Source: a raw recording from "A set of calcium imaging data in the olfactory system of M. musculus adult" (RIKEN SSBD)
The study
Two-photon calcium imaging in living adult mice of olfactory sensory neurons, their axon terminals in olfactory bulb glomeruli, and mitral/tufted cells. The collection compares activity during nasal airflow and during odors at several dilutions.

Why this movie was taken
It is one trial of a concentration series that also includes weaker octylamine, a second odor ('Pna') and a no-odor blank. The mouse is tracheotomized, with artificial sniffing, one cycle per 0.6 s (inferred). The odor is octylamine 1:300 (inferred from the file label). Mitral/tufted cells, probably their dendrites in glomeruli (inferred), carry GCaMP3, brighter when calcium rises; genotype is not given. Both panels show the same 509 x 24 µm strip. Top: fluorescence in gray, fixed contrast, lightly smoothed. Bottom: dF/F against the mean of 37-42 s, blurred 4 µm: black no change, red +30%, yellow +80%, white +150% or more, blue -25%, cyan -50%. 377 frames, 0.106 s apart, each the mean of 3 scans, cover 37.0-76.9 s of a 77 s recording. Stimulus and sniff times are unknown. Motion, bleaching and detector offset are uncorrected.

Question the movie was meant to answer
Does mitral/tufted calcium change during the octylamine trial, and if so where along the strip, when, and in which direction?

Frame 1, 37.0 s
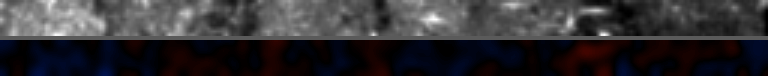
Mitral and tufted cells are the output neurons of the olfactory bulb, and here they are close to their resting state. Each sends an apical dendrite into a glomerulus, where sensory axons sharing one odorant receptor release glutamate onto its tuft. Periglomerular and other local interneurons inhibit the same circuit, so an odor can raise calcium in one glomerulus while silencing cells in another. GCaMP3 reports the calcium that enters these dendrites with synaptic drive and spiking. Because the mouse breathes through a tracheotomy, artificial sniffs set nasal airflow, which in other work can itself drive sensory neurons mechanically. The trial asks what fairly concentrated octylamine adds to that ongoing input.

The strip holds fine-textured, GCaMP3-bearing neuropil, probably dendritic tufts, with a few brighter processes. Darker gaps interrupt it and could be glomerular borders, blood vessels or unlabelled tissue. Calcium differs only faintly from the 37-42 s mean, in small patches of both signs. The clearest rise lies beside the bright processes bordering one dark gap, while the densely labelled neuropil at the opposite end sits slightly below its mean. Such weak, scattered differences fit spontaneous or sniff-locked activity, but noise or tissue movement could produce them too; no glomerulus-sized response stands out.

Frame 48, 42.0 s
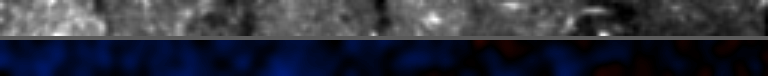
Mitral/tufted dendrites across the strip take in calcium in small pulses that recur every 0.6 s, so they are probably being driven by the artificial sniffs even without odor. In other work, clean nasal airflow alone locks some mitral/tufted cells to the breathing rhythm (PMC3027679, rat), and sensory neurons respond to air pressure. The densely labelled territory at one end swings most, about 6% either side of its mean, and the territory beside the mid-strip gap is nearly empty of rhythm.

The pulses vary from cycle to cycle and by territory. The first territory peaks about 11% above its mean near 38.0 and 39.1 s, and the rise stops at its dark border. Its neighbor has its strongest pulse, about 10%, at 40.3 s, up to the next gap. The neuropil texture holds still while whole compartments brighten, which favours calcium over movement and makes those gaps probable glomerular borders. Cells sharing a glomerulus also share sensory input, so a common drive is the simplest reading.

At 42.0 s the strip is between pulses, so its slight low is a trough of the rhythm rather than inhibition. The blank trial pulses in the same way over these seconds, so none of this can be assigned to octylamine.

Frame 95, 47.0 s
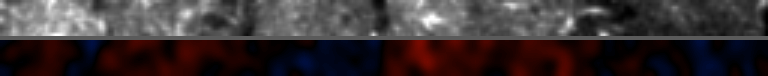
Mitral/tufted dendrites keep pulsing on the 0.6 s rhythm, and the balance between territories shifts slowly. The third region, between the mid-strip gap and the bright processes beside the far gap, pulses on every cycle, as it did before, and its mean drifts about 1-2% up. Its largest pulse, about 10%, comes at 45.2 s. Each pulse stops sharply at the mid-strip gap and spans both densely and sparsely labelled neuropil, so these dendrites probably share a drive, within one glomerulus or across two.

The first two territories go on pulsing while their means sink by 3-4%. Near 45 s the second misses a cycle just as the third fires its largest pulse, then recovers, and by 47.0 s all three rise together. One territory can therefore fail to follow a sniff that its neighbors follow, which argues against a whole-field brightness or focus shift. Local inhibition or chance variation in sensory input could cause such a miss. The territory between hardly takes part, swinging by only 1-2%.

The first territory leads the third by about 0.06 s on each cycle, so they are driven by the same sniffs with slightly different timing. Nothing is sustained, so an octylamine response is not evident.

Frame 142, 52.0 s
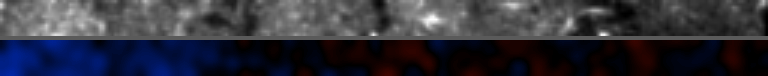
All the main mitral/tufted territories stay locked to the 0.6 s rhythm, while the first two pulse around a lower level. The first still swings about 5% either side of a mean now 5% down, and the second 2-3% around a similar low, so their troughs reach 9-13% below the 37-42 s mean. The weak rise at 47.0 s was one pulse of this train, and the lows near 50.3 and 52.0 s are ordinary troughs. The third region pulses by about 4% around a mean slightly above baseline.

The pulses continue at nearly full size, so these dendrites are still being driven by each sniff and have not been silenced. The sunken level could reflect less calcium between sniffs, a small loss of tonic sensory input, or bleaching. Uniform bleaching fits poorly, because the third region does not sink.

The first two territories sink by about the same amount in the blank trial over this period. That makes odor-evoked lateral inhibition an unlikely cause, and no octylamine excitation appears.

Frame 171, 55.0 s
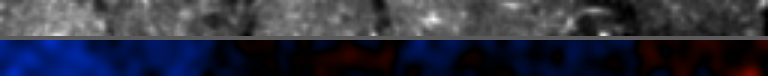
The mitral/tufted territories keep following the 0.6 s rhythm, so the apparent recovery and relapse of the first two are successive pulses. The second territory has two of its stronger pulses, 3-4% above its mean, at 52.4 and 53.0 s. The first peaks near its mean at 52.9 s and falls to 12-13% below it between pulses. The third region pulses up to 7% near 54.2 s, and the low across much of the strip at 54.0 s is a shared trough.

The first territory rises and falls slightly ahead of the others, by about 0.03 s relative to the second and 0.06 s relative to the third, which is the same lead as before. This steady order fits separate glomeruli receiving the same sniff with different delays, from sensory-neuron timing or local circuitry.

By 55.0 s the first territory is falling again after a weaker peak at 54.7 s, and the far dendrites beyond the last gap are still near their mean. The blank trial shows the same kind of pulsing and low in the first two territories, so an octylamine response is still not evident.

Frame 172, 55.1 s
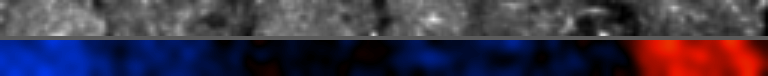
A fourth group of mitral/tufted dendrites, beyond the far gap, abruptly takes in calcium, and this is the strongest rise so far. Within a single 0.1 s step its fluorescence climbs from near its mean to about 20-30% above it, and the formerly dim neuropil brightens with its texture. The rise fills about 85 µm up to the strip's end, close to a typical mouse glomerulus, whose median effective diameter is about 78 µm (PMC12686850), and stops sharply at the gap. So the gap is probably a glomerular border, and many dendrites sharing one input probably fired nearly together, as a volley from sensory axons would make them do.

Until now this territory had pulsed by only about 1% on each sniff, so this is a different order of response. Calcium elsewhere changes less. The first territory, already low, falls a few percent further when its 0.6 s rhythm should be lifting it, and the third region is also falling.

A local focus shift is unlikely given the sharp border, and the blank trial has no such rise at this time. The onset is therefore probably the octylamine response, though persistence would strengthen that.

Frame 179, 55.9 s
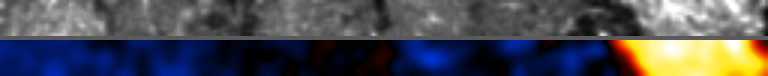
The mitral/tufted dendrites beyond the far gap turn their abrupt onset into a strong calcium rise, while the other territories lose their sniff rhythm. Fluorescence there climbs to about 80% by 55.4 s, pauses at about 90% near 55.5 s, then steps to roughly 95-135% by 55.9 s. The two steps lie about half a second apart, so they fit volleys on successive 0.6 s sniffs, summed because GCaMP3 decays slowly. The dendrites brighten in place within the same border, which favours one strongly driven glomerulus over spreading calcium or a focus shift.

The first territory misses the pulse due near 55.25 s and sinks to about 20% below its mean by 55.7 s before partly recovering. The third region does not pulse either and slides steadily to about 5-9% below its mean. The second is flat near 7% low. In the blank trial these territories also dip somewhat after 55 s, but they keep pulsing.

The loss of pulses is therefore probably part of the octylamine response. Periglomerular or granule-cell inhibition recruited by active glomeruli could cause it, as could an odor effect on the sensory neurons that respond to airflow.

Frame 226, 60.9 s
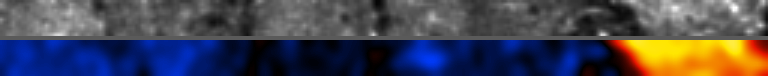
The mitral/tufted dendrites beyond the far gap are re-excited on every sniff while much of the strip falls silent. Their calcium stays high for 5 s, sagging from about 115% to about 65% on average, with a 0.6 s ripple of about 7% either side riding on the sag. So each sniff delivers a new volley and the response is not one burst with slow GCaMP3 decay. Sensory adaptation, presynaptic inhibition of the axons or periglomerular inhibition could each cause the sag.

The third region has lost its pulses almost completely and sits 7-12% below its mean, deepest over its bright processes. The second barely pulses, about 9% low. The first still follows the sniffs at about half its former size, around a mean 14% down. In the blank trial all of them keep pulsing, so this suppression depends on octylamine.

The far glomerulus alone is not enough to explain it. Octylamine at 1:8100 excites that glomerulus just as strongly, yet the third region pulses normally after a brief dip. The suppression thus grows with concentration beyond this glomerulus's own output. Other glomeruli recruited outside the strip may inhibit these dendrites, in line with work in which stronger overall excitation brings stronger suppression (PMC11908152), or concentrated odor may act on the sensory neurons themselves.

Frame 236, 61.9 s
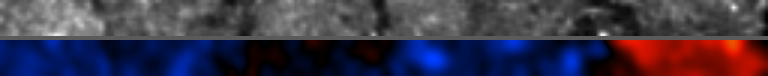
The mitral/tufted dendrites beyond the far gap lose most of their calcium within a second, so their excitatory drive has dropped sharply. Their rise shrinks from about 65% to 20% on average, halving in about 0.4 s once the fall is under way, which is near the pace at which GCaMP3 falls between pulses here. A small pulse at 61.3 s interrupts the fall on the 0.6 s rhythm, so a weakened sniff-driven volley probably still arrived.

The whole glomerulus dims together inside an unchanged border, with one patch around a bright process near the strip's end staying higher. This favours loss of shared input, most simply the end of octylamine delivery about 6 s after the response began. The same glomerulus falls at nearly the same time with weaker octylamine, which fits a timed stimulus better than fatigue at this concentration.

The first territory keeps its reduced sniff rhythm. The third region stays silent and 8-12% low, and the second nearly so, although the glomerulus that was excited is losing its calcium. No rebound is visible, so the suppression outlasts the strong excitation at least briefly.

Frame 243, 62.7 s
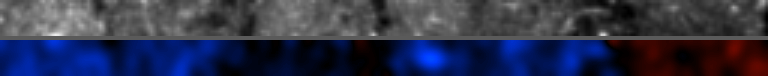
The mitral/tufted dendrites beyond the far gap clear nearly all their remaining calcium, so they are no longer being strongly driven. Their rise falls from about 20% to 5% in 0.7 s, halving roughly every 0.4 s, and no clear step up interrupts the fall although more than one 0.6 s sniff passes. Any remaining sniff-driven input to this glomerulus must be weak.

The neuropil beside the gap and a patch at the bright process stay highest until about 62.3 s, and then the gap side fades too. Some dendrites may clear calcium more slowly, but these percentages are noisy over dim tissue. The glomerulus has not dropped below its mean, so strong after-inhibition is not evident.

Sniffs are still reaching the bulb, because the first territory keeps pulsing by about 3% on the 0.6 s rhythm. The third region stays silent about 8-12% below its mean even though the far glomerulus is nearly quiet. With weaker octylamine the third region is pulsing clearly by now, so recovery here is slower after the concentrated odor. Residual odor in the nose or slow inhibition could hold it down, but ongoing output from the far glomerulus is a poor explanation.

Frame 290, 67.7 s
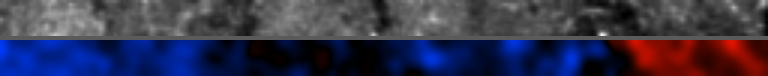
The mitral/tufted dendrites beyond the far gap take in calcium again, so 62.7 s was a trough before weaker activity. Their mean rise climbs from about 5% to 9-11% by 63.6 s, eases to 8% near 64.7 s, then settles at 13-17% through 67.7 s, reaching 20-25% beside the gap. The same neuropil beside the gap and near the strip's end leads, behind the same border, so the glomerulus is probably being re-driven. The 0.6 s rhythm is nearly absent from it, so this drive is slow or tonic and does not come as separate volleys. Residual octylamine leaving the mucosa gradually could supply it. Both weaker octylamine trials also keep a raised level here after the main response and the blank does not, which supports an odor aftereffect over drift.

The first territory still pulses on every sniff, by about 3% around a mean 14% low, so its lift near 66.8 s is one pulse of that train. The second pulses by only about 1% and the third region is still almost silent, 8-11% low. Their loss of rhythm has now outlasted the strong excitation by more than 5 s, so a lasting effect of concentrated octylamine on their input, or a slow inhibition, is more likely than inhibition tied to the far glomerulus's output.

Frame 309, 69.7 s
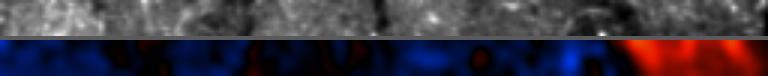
The mitral/tufted dendrites beyond the far gap gain a little more calcium while the sniff rhythm starts to return elsewhere. Their mean rise stays near 13-15% until about 68.6 s, then climbs to 19-21% by 69.7 s, with 30-35% beside the gap. It rises near 68.9 s, eases and rises again within the same glomerular border, so renewed sensory input is the simplest reading. This input is still far weaker than during the main response. Lingering octylamine or a more excitable circuit could each produce it.

The first territory pulses on every 0.6 s cycle by about 4%. The second, almost flat since the odor response, now pulses by about 2% and lifts to 3% below its mean at 69.7 s. The third region, silent for some 14 s, shows its first small pulses and rises from 10% to about 7% below its mean. Sniff-driven input is therefore beginning to reach these dendrites again, consistent with octylamine slowly clearing or slow inhibition fading. This recovery happens while the far glomerulus strengthens, so its activity is not suppressing them in proportion.

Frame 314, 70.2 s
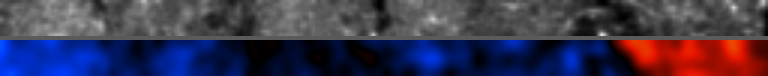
The mitral/tufted territories that had been following the sniffs lose calcium after a last shared pulse, so the input that drives their rhythm is probably stopping. The first, second and third territories peak together at 69.7-69.8 s, 3-6% below their means. The densely labelled first territory then falls step by step for 0.4 s to about 19% below, past the 14-17% lows of its recent cycles, and the second and third fall to about 10% below. Their neuropil dims in place. The first territory's earlier pulses kept a strict 0.6 s spacing, so this deeper fall is a departure from the rhythm.

In the blank trial and at the other octylamine concentrations the same territories begin a comparable fall at about 70.0 s. The likeliest cause is therefore a change in nasal airflow at a set time in the protocol, such as the end of artificial sniffing, and not inhibition evoked by octylamine. In other work, stopping airflow through the nose removes the bulb's breathing rhythm (PMC3027679, rat).

The far glomerulus does the opposite and edges up from about 21% to 25%, so a whole-field brightness change is unlikely and its drive does not depend on the same pulses.

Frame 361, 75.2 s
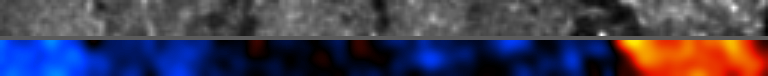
The sniff rhythm is gone from every territory, and the far glomerulus alone gains calcium. The first territory reaches about 25% below its mean by 70.6 s and stays there, the second settles about 12% low and the third 7-10% low, all without 0.6 s pulses. In the blank trial the first three territories fall to similar or greater depths at the same time. This sustained low therefore needs no octylamine and no inhibition from the far glomerulus. It most probably shows how much of their resting calcium came from sniff-driven airflow, which appears to have stopped.

Beyond the far gap the mitral/tufted dendrites climb from about 25% to 44% on average by 73.5 s, and to 60-65% beside the gap, then hold. This ramp takes seconds, unlike the abrupt 55.1 s onset, and carries no pulses. The same dendrites fall about 18% in the blank trial at this time, but rise to about 43% after octylamine at 1:2700 and 1:8100 too, so local drift is a poor explanation. Octylamine retained in the nose probably keeps exciting them once airflow no longer flushes it out, or loss of sniff-driven inhibition may release them. The territory between stays near its mean, as it does in the blank.

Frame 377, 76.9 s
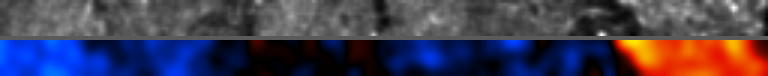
The mitral/tufted dendrites beyond the far gap hold their late calcium rise to the end of the recording, at about 42-47% on average and highest beside the gap. In 1.7 s they neither build clearly nor decay. Because the main response fell by half in about 0.4 s once its input failed, calcium at this level needs continuing input. No 0.6 s ripple is present here or in any other territory, so the drive is tonic and not sniff-locked, as residual octylamine in still air would provide. Steadiness alone would not exclude slow drift, but the weaker octylamine trials reach the same level and the blank trial stays below its mean.

The first territory stays about 25% low and the second and third about 6-11% low, with no rebound, matching the state of a strip without sniff-driven input in the blank. The territory between lifts by only a few percent near 76.6 s. It shows a larger lift of this kind near the end of the blank trial, so this is probably spontaneous.

Overall, octylamine strongly excited one glomerulus-sized territory from 55.1 s and abolished sniff pulses in the third region. The deepest lows after 70 s are not odor-evoked.

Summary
Mitral and tufted cells collect odor input through apical dendrites in glomeruli, where axons of sensory neurons sharing one receptor release glutamate and local interneurons inhibit. GCaMP3 reports the resulting calcium entry. From 37 to 55 s the first three territories pulsed every 0.6 s, by up to about 6% either side of a slowly changing mean, probably driven by the artificial sniffs. The blank trial pulses in the same way.

At 55.1 s dendrites in an 85 µm territory beyond the far gap abruptly took in calcium, averaging about 115% by 55.9 s, with a 0.6 s ripple. Their response sagged to about 65% by 60.9 s and fell to 5% by 62.7 s. Meanwhile the third region lost its pulses and sank 7-12%, the second nearly lost them, and the first kept weaker ones. The far territory climbed back to about 15%, then to 21% by 69.7 s, as weak pulses returned elsewhere. From 70 s all rhythm stopped. The first territory fell to 25% below its mean, while the far one rose to about 44% and held. The territory between stayed near its mean.

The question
Yes, calcium changes in both directions. The clearest change is an increase confined to one glomerulus-sized territory at the strip's far end. The 55.0 s frame shows it near its mean, the 60.9 s frame shows it strongly active, and the 76.9 s frame shows the late rise. The blank trial has neither rise, and weaker octylamine gives both, so octylamine is the likely cause. The odor also suppresses sniff pulses, most completely in the third region, from 55 s until nearly 70 s. The early sag of the first two territories and the deep low after 70 s also occur in the blank, so they are not odor-evoked. Stimulus and sniff times are inferred from these matches, not recorded.

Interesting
1. The third region's sniff pulses vanish at 1:300, shrink at 1:2700 and persist at 1:8100, although the far glomerulus is excited about equally in all three. I am fairly sure of the pattern, less of its cause, since each concentration is one trial. Inhibition from other glomeruli or a direct odor effect on sensory neurons could explain it. Imaging sensory axons in the same glomerulus, with and without local GABA-receptor block, would separate these.

2. When the rhythm stops at 70 s, most territories fall but the far one rises, by a similar final amount after all three octylamine concentrations. Retained odor in still air or release from sniff-driven inhibition could cause this. Continuing airflow after the odor, or stopping it without odor while recording flow, would test it.

3. During the main response the far glomerulus follows each sniff, but its late plateau has no ripple, so its drive shifts from sniff-locked to tonic. I am fairly confident of this, because the same dendrites did show 0.6 s ripples earlier. Changing the sniff rate while recording airflow would confirm that the pulses follow the sniffs.

